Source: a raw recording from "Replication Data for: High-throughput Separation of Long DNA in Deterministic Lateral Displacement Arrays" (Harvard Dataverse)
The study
The authors push purified, dye-stained DNA by pressure through PDMS micropillar arrays, in which each pillar row is slightly shifted sideways so that objects may be sorted by size. They vary DNA length, concentration and flow speed. There are no cells or enzymes; motion is passive transport.

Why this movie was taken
It is one of many recordings, each at one pressure, collected to measure where DNA lies across the channel at the array's inlet or outlet. Here 5 kbp fragments at 32.7 µg/mL, in 5x TE with 3% beta-mercaptoethanol and Pluronic, are filmed at the outlet region at 20 mbar (mean speed in the gaps about 110 µm/s). Sample enters along one side beside DNA-free buffer; flow is inferred to run bottom to top. Grey is widefield fluorescence of YOYO-stained DNA; pillars are unstained (pitch about 18 µm, gaps 2.8 µm, row shift 1/50). 10x, 1.6 µm per pixel, field about 819 µm; single molecules are not expected to be resolved. 220 consecutive frames, 32.5 ms apart (31 ms exposure), 26.41 to 33.52 s of a 60 s recording; flow start unknown. Light smoothing, fixed contrast, gamma 0.7.

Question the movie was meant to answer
How is 5 kbp DNA distributed across the array outlet at this concentration and flow speed?

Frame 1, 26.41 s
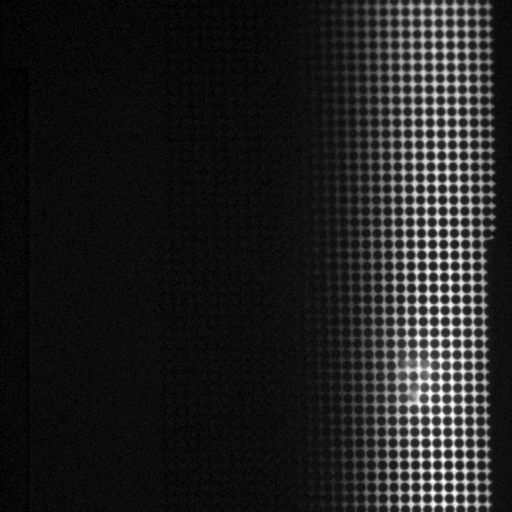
This is a sorting device for DNA, with no living parts: purified 5 kbp fragments, stained with YOYO, are carried by pressure between unstained PDMS pillars. In deterministic lateral displacement, coils small relative to the gap should zigzag with the fluid, while larger ones are bumped along the tilted pillar lines. From the standard rigid-sphere formula, the critical size here is about 0.6 µm. A 5 kbp coil is probably smaller and is soft, so weak displacement plus diffusive spreading is expected. The recording tests where this DNA ends up at the outlet at 32.7 µg/mL and 20 mbar.

DNA now occupies roughly one side's third of an array about 530 µm wide, falling to half its peak signal some 160 µm from the side wall. It is densest a few columns in from that wall and thins over many columns, leaving the far side essentially DNA-free. That gradual edge fits diffusion, possibly with partial displacement. If flow runs upward as inferred, the pillar lines lean away from the DNA-rich wall, so the DNA has not been bumped all the way across; inlet data would be needed to say how far it moved. In one small patch the signal extends over the pillars, as stuck DNA, an aggregate or sample lying over faulty pillars would do; one frame cannot tell.

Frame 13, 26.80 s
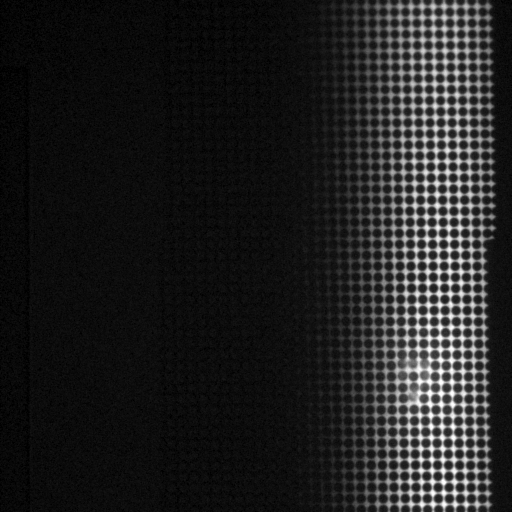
The DNA is streaming through the array while its distribution holds steady. Over 0.39 s the dense columns near the side wall and the gradual fade toward the buffer side stay in place, but small rises and dips in signal, about 2% in the core, pass from each space to the next one downstream in 0.16–0.20 s. They run along the inferred flow at about 100 µm/s, close to the stated gap speed, so the DNA seen here has advanced about two pillar rows. The unchanged pattern is therefore maintained by new DNA replacing what leaves. Single coils are unresolved, so these are probably chance crowdings of many coils. A 5 kbp coil typically diffuses at a few µm²/s, so it would wander only 1–2 µm sideways in this time. The broad edge must therefore have built up mostly upstream, over a much longer transit.

The patch over the pillars keeps its position and shape, which argues against an aggregate drifting with the flow. Stuck DNA or sample filling a fault in the device remain possible.

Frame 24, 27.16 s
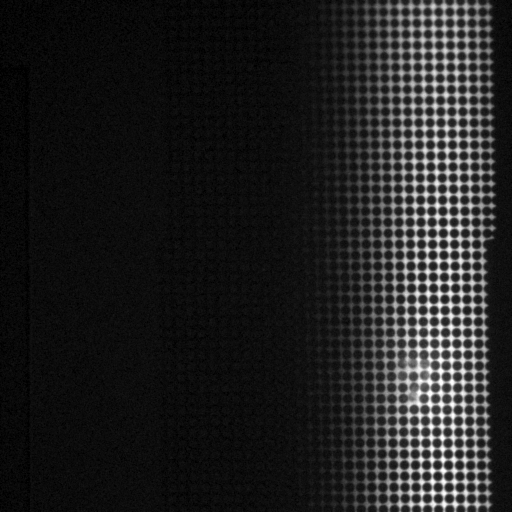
The DNA keeps flowing through an unchanged outlet profile: its small density fluctuations move about two more rows downstream in 0.36 s, at roughly 100 µm/s. By now 0.75 s has passed since the first frame, and DNA moving at that speed has advanced about 75 µm, or four rows. Yet the dense columns and the fade toward buffer stay in place, so supply from upstream is even over that distance.

The near-smoothness is informative in itself: nothing spans many spaces as a band or wave of denser DNA. In similar arrays, λ-phage DNA at 400 µg/mL, about four times overlap, forms such collective waves when driven fast [PMC10893274]. Here the sample is probably below overlap: a rough estimate puts overlap of 5 kbp coils at 100 µg/mL or more, so at 32.7 µg/mL they should not entangle.

The patch over the pillars remains fixed.

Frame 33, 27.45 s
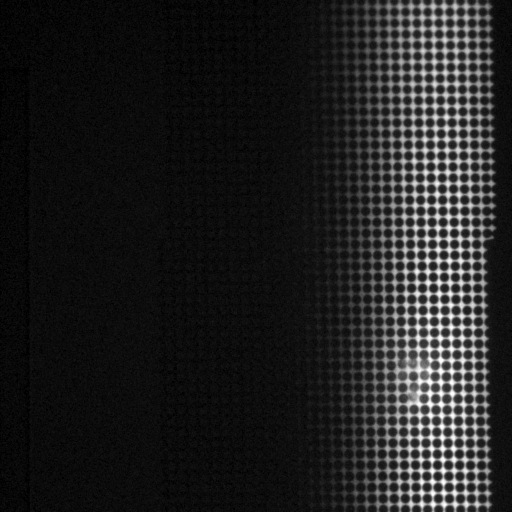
The DNA stream keeps moving at about 100 µm/s through its steady distribution: over 0.29 s its density fluctuations pass one to two rows, while the dense columns, the fade toward buffer and the patch stay in place. About 1 s has now passed, roughly six rows of travel, so supply and loss balance.

The side wall offers a clue to sorting. The array's edge steps outward partway along it, opening an extra space beside the wall, as expected where tilted pillar lines are periodically reset. The fluctuations move toward the wider part, and within one or two rows past the step DNA fills the new wall-side spaces to nearly their later level. Coils that were firmly bumped should leave such spaces depleted for longer; at 500 mbar they do stay depleted for about three rows. At this slow speed DNA therefore gets in quickly, probably with help from diffusion.

Even so, the signal beside the wall is clearly lower than a few columns in, about 60% of the peak. The same columns are among the brightest at 500 mbar, so uneven illumination cannot explain it; weak displacement away from the wall could.

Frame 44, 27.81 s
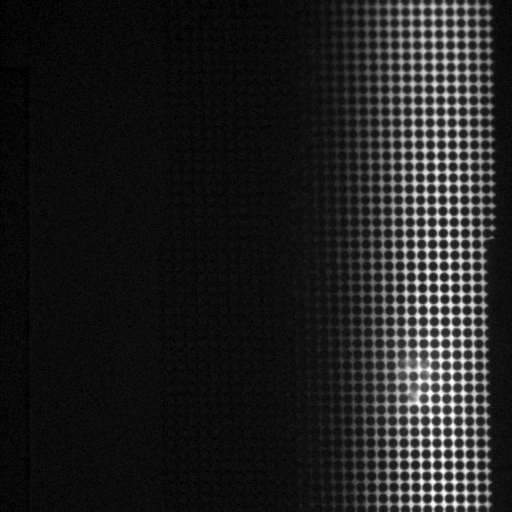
The DNA moves about two more rows in this 0.36 s, at roughly 100 µm/s, while the dense columns, the fade toward buffer and the patch all stay in place.

How strongly this supports balanced supply depends on how far the molecules have travelled, and they do not all travel alike. The fluid races through the 2.8 µm gaps but slows in the wider spaces and near floor and lid. Assuming round pillars and conserved flow, the average advance is about 40 µm/s, so the fluctuations that can be followed probably ride in the faster fluid, with slower DNA lagging behind. Fast DNA has moved about 140 µm, or eight rows, since the first frame and would cross the whole field in about 8 s; average DNA would need about 20 s, longer than this clip, so slow drifts in supply could be missed.

Even complete bumping at the 1/50 shift would move DNA only about 16–18 µm sideways across this field, about one column. The profile seen here was therefore set mainly upstream.

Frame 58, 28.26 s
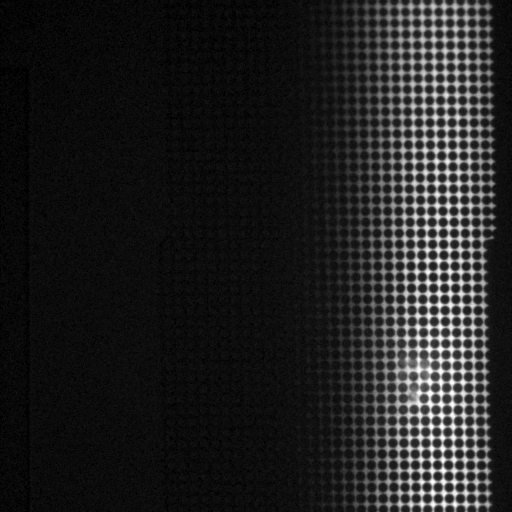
The DNA continues downstream by two to three rows in 0.45 s, and its profile remains steady.

The width of the fade can test how far simple diffusion explains this outlet profile. DNA drops from 90% to 10% of its peak over about 125 µm. If that edge began sharp, coils diffusing at 2–3 µm²/s would need several minutes to blur it this much. At the estimated 40 µm/s average, that corresponds to one to two centimetres of array, a plausible length, though it is not given here. Diffusion is therefore enough for the width, but not for the whole profile. A stream spreading by diffusion alone against a wall should stay densest at the wall, yet here the DNA peaks some 80 µm away from it. Nor does the width follow the square root of time as diffusion would: it is about 143, 124 and 107 µm at 10, 20 and 50 mbar. In other displacement arrays, diffusion and the pillar flow combine so that a tenfold faster flow hardly narrows the stream [PMC7559514]. Diffusion coupled to weak bumping is the likelier reading; inlet profiles would help separate them.

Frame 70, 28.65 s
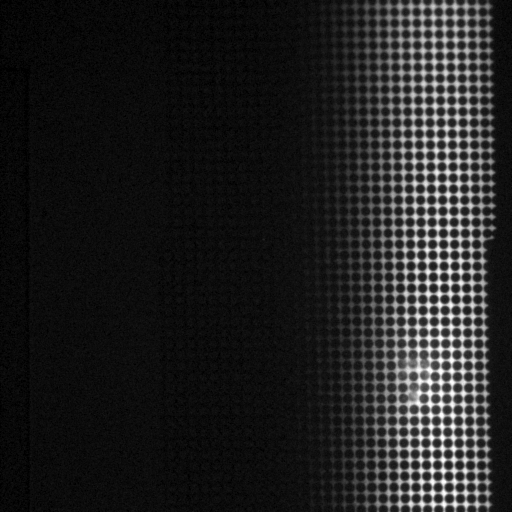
The DNA stream advances about two rows in 0.39 s, carrying its small density fluctuations with it, and its outlet distribution stays the same.

One standing feature is worth explaining. DNA in the dense columns fluoresces about 18% less at the downstream end. Sideways diffusion or bumping within this field is too small to dilute the core that much. Photobleaching is possible in principle, because molecules spend roughly 8–20 s crossing the lit field, but at 500 mbar DNA crosses some thirty times faster and the signal falls by nearly the same fraction. The blank PDMS beside the array dims in the same direction. Uneven illumination is therefore the cause, and the DNA is probably neither diluted nor noticeably bleached along this stretch.

The steady brightness of the stream is not by itself proof of renewal by flow; the fluctuations moving downstream are.

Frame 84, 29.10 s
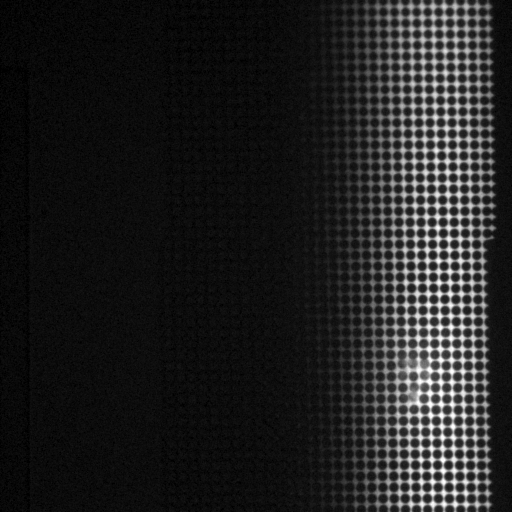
The DNA moves two to three rows downstream in 0.45 s, about 0.18 s per row for the DNA that can be followed, and its profile stays steady.

That pace allows bumping and diffusion to be compared step by step. Full bumping would move a coil sideways by the row shift, about 0.36 µm. At 2–3 µm²/s, free diffusion moves it roughly 1 µm in either direction per row, or 1.5 µm for the slower average coil, so at this slow flow molecules probably wander repeatedly in and out of the thin fluid layer next to each pillar where bumping is decided, blurring any size cutoff. Bumping accumulates in one direction, however: over a guessed 1 cm of array it would total about 200 µm, against some 35 µm of diffusion. The DNA lies between the extremes. Its outer edge reaches half-height about 164 µm from the wall, against 66 µm in the 500 mbar recording, so coils at this speed have probably been shifted part of the way without being bumped consistently.

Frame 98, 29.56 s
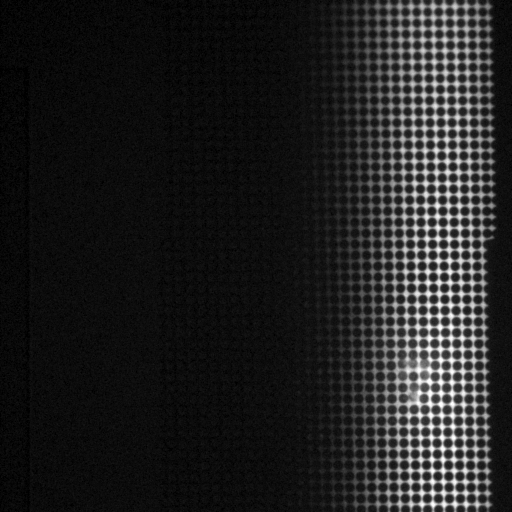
The DNA stream moves another two to three rows in 0.46 s, and its outlet distribution is unchanged.

At this flow, the coils probably stay close to their resting shape. With 110 µm/s through 2.8 µm gaps, the shear rate near the pillars is roughly 200 per second. Scaling from known relaxation times of longer DNA, a 5 kbp coil should recover its shape within a few milliseconds, so shear would barely stretch it, and the slower acceleration into each gap even less. The coils are too small to resolve here, so this remains an estimate.

An unstretched 5 kbp coil is about 0.4 µm across, below the 0.6 µm critical size, so simple sorting theory would leave it with the fluid. The DNA nevertheless peaks about 80 µm from the wall, whereas at 500 mbar it peaks within about 20 µm of it. Small coils can apparently gain some displacement when flow is slow enough for diffusion to act within each row, as models of these arrays that include diffusion would allow [PMC7559514].

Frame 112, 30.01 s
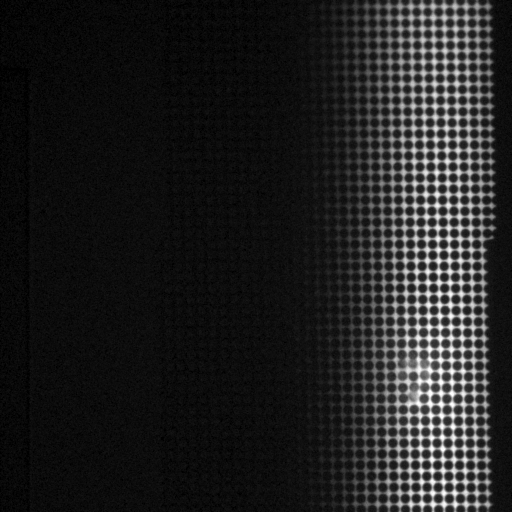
The DNA keeps flowing at about 100 µm/s, two to three rows in 0.45 s, through a steady profile.

Molecule numbers explain both why the stream looks so smooth and why its motion can still be followed. At 32.7 µg/mL, 5 kbp DNA amounts to about six molecules per cubic micrometre. With a channel about 10 µm deep, as in related devices [PMC10893274], each space between pillars in undiluted sample would hold several thousand coils, so random arrivals and departures should change its signal by 1–2%. The moving fluctuations measure about 2% in the core and about 5% where DNA is some sevenfold thinner, the rise expected if they come from counting separate coils. The glow is therefore an average over a crowd, and the drifting unevenness is probably that crowd's chance variation.

The same count means neighbouring coils sit only about 0.5 µm apart, close to their own estimated 0.4 µm width. They are below overlap but could still disturb one another through the fluid, without producing any visible collective pattern here.

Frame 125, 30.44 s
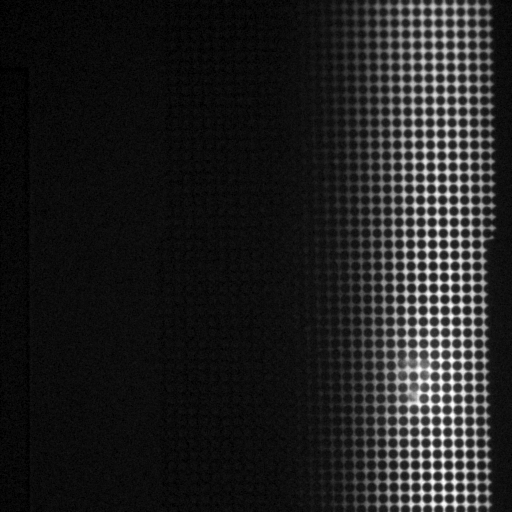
The DNA advances about two rows in 0.43 s and keeps its outlet distribution. Since the first frame, DNA in the faster fluid has moved about 400 µm, or some 22 rows, so supply is even over at least that distance.

The fixed patch is best read as sample lying over faulty pillars. Several neighbouring pillars in it glow faintly across their tops yet stay darker than the spaces around them, as if a thin layer of DNA solution covered them. The signal on those tops fluctuates by about 3%, much like the stream and more persistently than over ordinary pillars, as mobile DNA would. In recordings at 10 and 50 mbar the patch has the same shape and the same relative brightness, and at 500 mbar the part that the narrowed stream no longer reaches goes dark. Stuck DNA should have stayed bright there. Poorly bonded or low pillars are the probable cause. The fault barely alters the stream as a whole, but DNA in one column beside it takes about 0.25–0.3 s per row instead of 0.16–0.20 s, so it probably slows flow locally.

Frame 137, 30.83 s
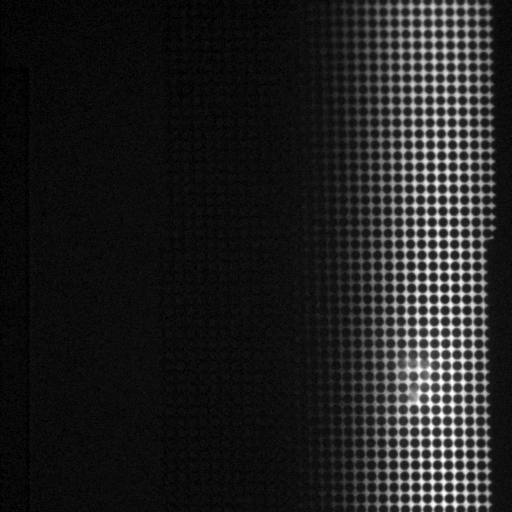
The DNA moves about two rows further in 0.39 s, and its profile stays steady.

The lower signal in the columns beside the wall deserves weight. It is not small: the wall-side column carries about 60% of the peak signal, which lies some 80 µm away. DNA cannot cross the wall, so diffusion should flatten the profile there within several minutes; something must keep renewing the dip. Uneven illumination is excluded, because in the same field at 500 mbar the columns at the wall are among the brightest. Fluid exchange where the pillar pattern meets the wall, a known disturbance in these arrays [PMC7770818], is unlikely to do it alone, because such slow viscous flow follows the same paths at any speed. Weak bumping of the coils away from the wall, effective only when flow is slow, is the likelier cause. The dip is shallower at 10 mbar, where diffusion has more time to refill it.

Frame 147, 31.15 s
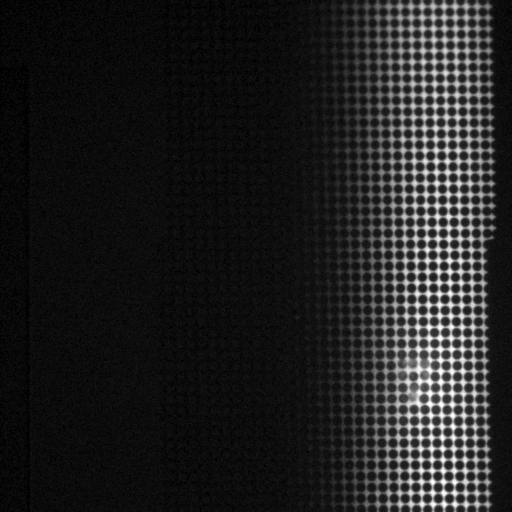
The DNA keeps its steady outlet distribution as it flows nearly two rows further in 0.32 s.

The array geometry shows how much the sorting argument depends on flow direction. Along the DNA-rich side, the pillar lines lean by roughly one part in 45–50, then the edge steps outward by about one column, matching the stated row shift and a periodic reset. The direction can be read from the DNA itself: its small density fluctuations appear in each space 0.16–0.20 s after the space before it, always in the direction in which the pillar lines lean away from the DNA-rich wall. The inferred flow is therefore confirmed, and bumping should carry coils away from this wall. Had it run the other way, bumping would hold coils against the wall and the dip beside it would be hard to explain. The stream's position, off the wall but far from crossing the array, fits partial displacement.

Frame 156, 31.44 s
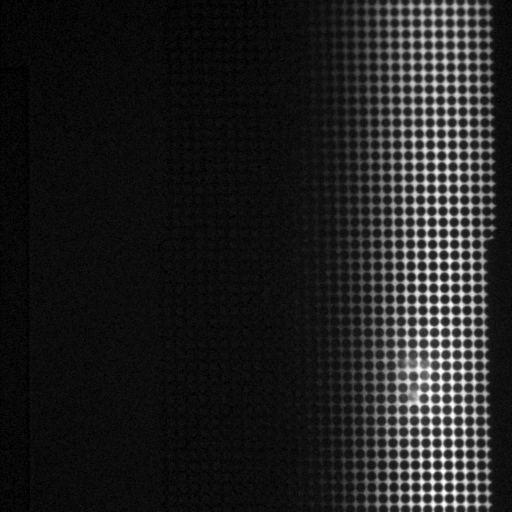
The DNA flows one to two rows in 0.29 s without change to its profile. Since the first frame, DNA in the faster fluid has moved about 500 µm, or some 28 rows.

The shape of the profile also says something about the sample. DNA forms one continuous stream, with no second band on the buffer side, where coils large enough to be bumped consistently would be expected. That fits a population of similar 5 kbp fragments transported in much the same way, without a sizeable fraction of much larger DNA or mobile aggregates.

Moving fluctuations can be followed through the thinning tail out to about 320 µm from the DNA-rich wall, where the signal is below 1% of the peak. Farther out the faint pillar pattern shows no detectable movement, and there the pillars are slightly brighter than the spaces between them, the reverse of DNA-filled columns. The light is also no stronger than over blank PDMS beyond the array. It is therefore probably scattered light, and any DNA there is below detection.

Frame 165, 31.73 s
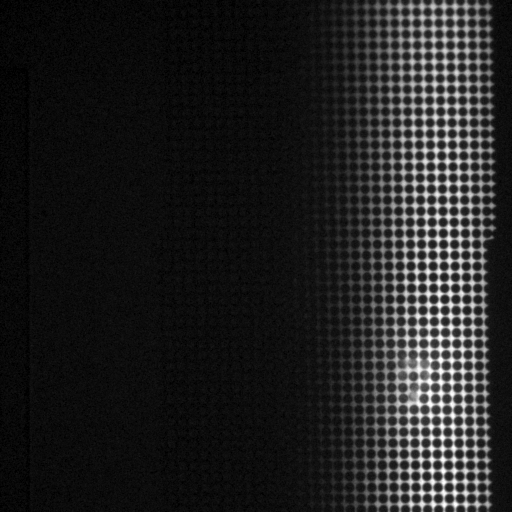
The DNA flows one to two rows further in 0.29 s, with its outlet distribution unchanged.

The surface chemistry seems to be doing its job. Bare PDMS is hydrophobic and can hold DNA; Pluronic is commonly added to coat it and reduce sticking. Throughout the stream the pillars stay dark, with no growing bright rims or new clumps, so DNA is not visibly accumulating on them. Even the fixed patch behaves like sample over faulty pillars rather than like stuck DNA. A thin, already saturated layer on the pillar sides would be missed, because at 1.6 µm per pixel it would merge with the DNA in the fluid beside it. Such a layer would not travel, however, and fluctuations move downstream through every DNA-filled column. With that caveat, the profile reports mainly mobile DNA rather than DNA left on the surfaces.

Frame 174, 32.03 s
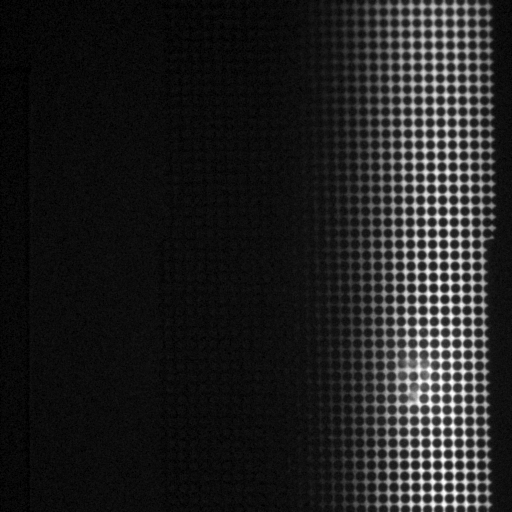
The DNA flows one to two rows in 0.30 s, and its profile stays steady.

The channel's depth could also affect how wide the fade is. Fluid close to the floor and lid moves more slowly than at mid-depth, so coils there have longer to spread sideways before reaching the outlet, and widefield imaging adds all depths together. The moving DNA shows such a spread: most of a fluctuation reaches the next space in 0.16–0.20 s, while a tail arrives later. Related devices are about 11 µm deep [PMC10893274], and a coil diffusing at 2–3 µm²/s would wander across that depth in roughly 20–30 s. Over the several minutes of transit estimated earlier, each coil would therefore sample fast and slow layers many times. The fade then probably reflects a common average transit time rather than separate fast and slow populations, so a single average speed remains reasonable for estimating diffusion.

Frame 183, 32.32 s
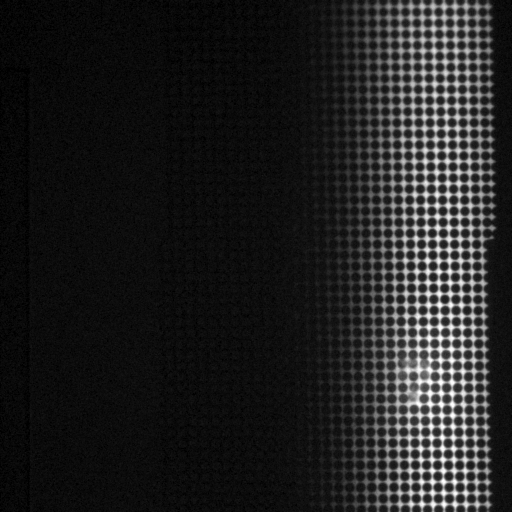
The DNA flows one to two rows in 0.29 s through a steady profile. Since the first frame, DNA in the faster fluid has moved about 590 µm, or some 33 rows.

The step in the side wall can be reread with the flow direction settled. DNA fills the extra wall-side spaces to nearly their later level within one or two rows past the step. Fluid turning into the widened edge must carry some coils in, but fluid paths in such slow viscous flow do not depend on speed, and at 500 mbar the first spaces stay largely depleted for about three rows. Time therefore matters, which points to diffusion: in the slow fluid of a newly opened corner a coil needs only to cross a 2–3 µm layer, one to two seconds at 2–3 µm²/s. At faster flow the incoming fluid has probably just run along the pillars and carries few coils. The filling here supports easy mixing between the bumping layer and its surroundings.

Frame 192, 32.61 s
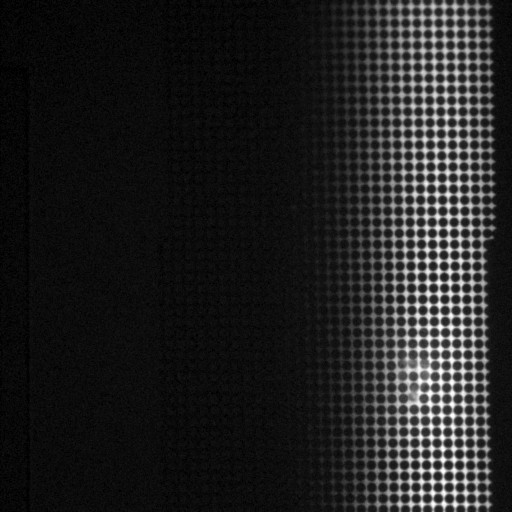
The DNA flows one to two rows in 0.29 s, and its outlet distribution is unchanged. Since the first frame, DNA in the faster fluid has moved about 620 µm, or some 35 rows.

The stain affects both what is measured and what is sorted. YOYO fluoresces strongly only when bound to DNA, so the profile reports dyed base pairs rather than molecule number. For fragments of one length, evenly stained, the two are proportional. YOYO also inserts between base pairs and lengthens the molecule, by about 36% when saturated [PMC3799460]. The staining ratio is not given, but coil size grows more slowly than length, so a 0.4 µm coil would probably reach less than 0.5 µm. It would still be below the estimated 0.6 µm critical size, with a smaller margin.

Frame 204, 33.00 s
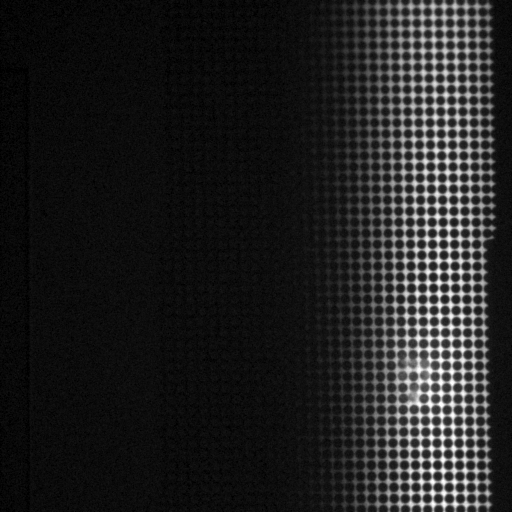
The DNA flows about two rows in 0.39 s and keeps its outlet distribution. Since the first frame, DNA in the faster fluid has moved about 660 µm, or some 37 rows.

The buffer helps explain why coil size alone is a fair guide to sorting here. DNA is strongly negative and PDMS surfaces usually carry some negative charge. In very dilute salt such repulsion can push particles off the pillars and make them behave as if larger, while more salt screens the effect [PMC7770818]. In 5x TE, dissolved ions should screen that repulsion within roughly 1–2 nm, negligible beside a coil of about 0.4 µm or a 2.8 µm gap. Electrostatic bumping is therefore unlikely to cause the partial displacement seen here. The 500 mbar recording, in the same buffer, agrees in that its DNA stays at the wall, although this set does not vary the salt.

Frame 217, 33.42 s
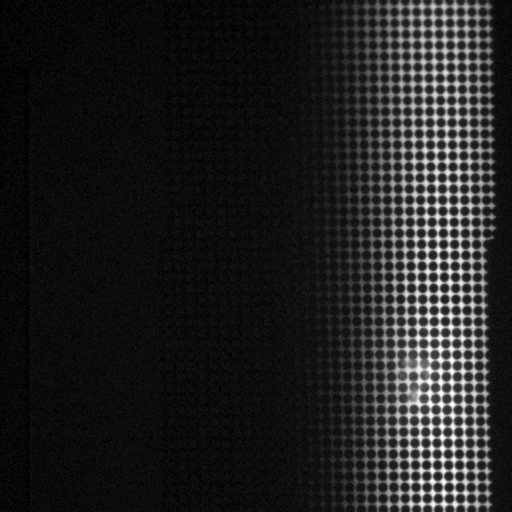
The DNA flows about two rows in 0.42 s, and its outlet distribution is unchanged. Since the first frame, DNA in the faster fluid has moved about 700 µm, most of the field, while average fluid should have moved about 280 µm. The clip shows stability over seconds, not over a full transit of the device.

For this sample, then, most visible 5 kbp DNA leaves as a single stream along one wall, with a broad edge, a peak some 80 µm from that wall and no separated band. Other pressures test the cause. If diffusion alone set the edge, it should narrow with the square root of speed, but from 10 to 50 mbar, almost fivefold faster, it narrows only from about 143 to 107 µm. The stream's position changes instead: its edge at half-height lies about 150–165 µm from the wall at 10–50 mbar but 66 µm at 500 mbar. That fits partial displacement aided by diffusion at slow flow and lost when flow is fast; without inlet profiles, a different sample width at each pressure is not excluded.

